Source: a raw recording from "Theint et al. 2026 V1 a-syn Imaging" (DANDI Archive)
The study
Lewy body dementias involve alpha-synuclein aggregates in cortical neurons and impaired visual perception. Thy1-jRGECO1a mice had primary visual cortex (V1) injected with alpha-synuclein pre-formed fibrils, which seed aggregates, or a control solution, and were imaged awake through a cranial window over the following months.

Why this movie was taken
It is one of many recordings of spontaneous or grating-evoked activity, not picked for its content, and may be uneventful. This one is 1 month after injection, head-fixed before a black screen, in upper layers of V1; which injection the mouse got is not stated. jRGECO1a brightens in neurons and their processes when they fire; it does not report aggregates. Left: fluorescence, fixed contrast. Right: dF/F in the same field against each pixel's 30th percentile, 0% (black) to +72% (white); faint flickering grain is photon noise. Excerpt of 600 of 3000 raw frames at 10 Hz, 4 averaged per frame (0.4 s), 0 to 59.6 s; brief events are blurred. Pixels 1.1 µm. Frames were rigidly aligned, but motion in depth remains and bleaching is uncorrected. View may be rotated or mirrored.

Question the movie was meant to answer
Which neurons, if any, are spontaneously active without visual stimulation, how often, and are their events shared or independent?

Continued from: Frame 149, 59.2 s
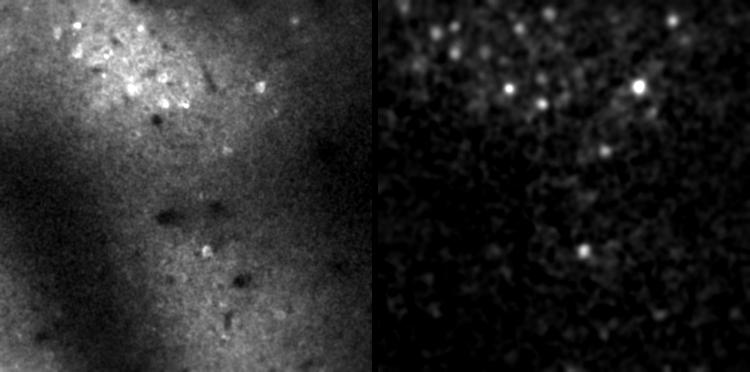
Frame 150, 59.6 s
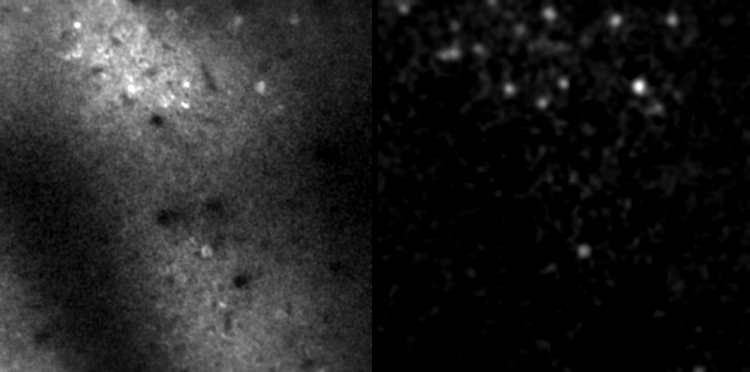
The upper-field group loosens within 0.4 s as the neuropil falls again. The two close neighbours that were strong at 59.2 s dim together but remain visible, and the lower-field soma also dims in place with its ring still clear. Calcium clearance after spiking slowed is the likeliest explanation. Because the neighbours were also weak together earlier, their parallel decline mildly supports shared input, though a joint loss of focus would look similar.

The strongest neuron stays high, with only a slight dimming, so it probably kept firing longer or started from more calcium. One soma below it vanishes even from raw fluorescence, while two others appear, one beside the dimming pair and one near the upper edge. More open, ring-shaped somata are also visible in the upper field, so a depth shift probably explains some of this exchange.

The minute therefore ends with sparse, changing activity: overlaps between cells are brief, and none is secure evidence of network-wide synchrony.

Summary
Pyramidal neurons in upper V1 exchange excitation through dense neuropil, and inhibition normally keeps their firing sparse. jRGECO1a reports that firing as calcium; in Thy1-jRGECO1a mice the signal halves in about 0.11 to 0.18 s (PMC6181368), so longer signals imply repeated spikes.

Over this minute, before a black screen, a few scattered neurons were active at a time and the active set kept changing. Two neighbours were bright together at 0.0 s, but one then returned alone. Some cells stayed raised for seconds, from 16.0 to 23.2 s and from 28.0 to 30.8 s. The deepest lull, at 12.8 to 13.2 s, left no cell above baseline.

Neuropil rose and fell over seconds, with surges peaking at 9.2, 23.6, 31.2 and 35.6 s, perhaps following shared synaptic drive. The tissue texture at these surges is alike, so the brain probably moved to a similar depth each time. A cluster of neighbours lit up at 24.0 s, just after the largest surge, and another upper-field group at 59.2 s.

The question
The movie answers partly. Individual neurons are active without visual stimulation: single somata stand far above baseline while neuropil is low, and one goes from a dim resting ring to intense brightness at 32.4 s in a steady plane.

Of roughly 70 places that brightened clearly, about two are strong at a typical moment and never more than about eight. The typical one is raised about 3% of the time, the busiest about a third, and most events last 0.4 to 0.8 s. These are rough values, because depth shifts, clearest near 8.4, 36.0, 47.6 and 56.0 s, add and remove cells.

Overlap across the population is no greater than unrelated timing would give, which favours mainly independent firing. Two neighbours, for example, hand over between 26.0 and 26.4 s. A few cells may share events, at 1.6 to 2.0, 24.0, 40.8 to 41.6, 49.2 and 59.2 s. Any effect of alpha-synuclein cannot be judged.

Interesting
1. Neuropil surges accompany similar depth states. Arousal or movement could excite cortex while displacing it, or displacement alone could brighten the signal; in other awake mice, shifts of several microns change apparent activity (PMC7318612). Confidence in the association is moderate, in its cause low. Recording pupil, running and a calcium-insensitive label with fast volumetric imaging would separate these.

2. Two neurons about 140 µm apart are bright together in three episodes, near 1.6, 49.2 and 59.2 s, more closely than unrelated timing would readily give. They could belong to a recurring ensemble. The last two episodes share a similar depth, so refocusing may help, although at 59.2 s the plane had settled before they brightened. One of them also fired alone at 7.6 s. Confidence in an ensemble is low to moderate; longer volumetric recordings would test it.

3. The silence at 12.8 to 13.2 s follows the surge near 9 s and comes with no change in plane. It could be a withdrawal of shared excitation, but even vessel shadows dim in proportion, so illumination or light collection may have changed. Confidence that the field dimmed is high, in the cause low. Monitoring laser power and a calcium-insensitive label would decide.

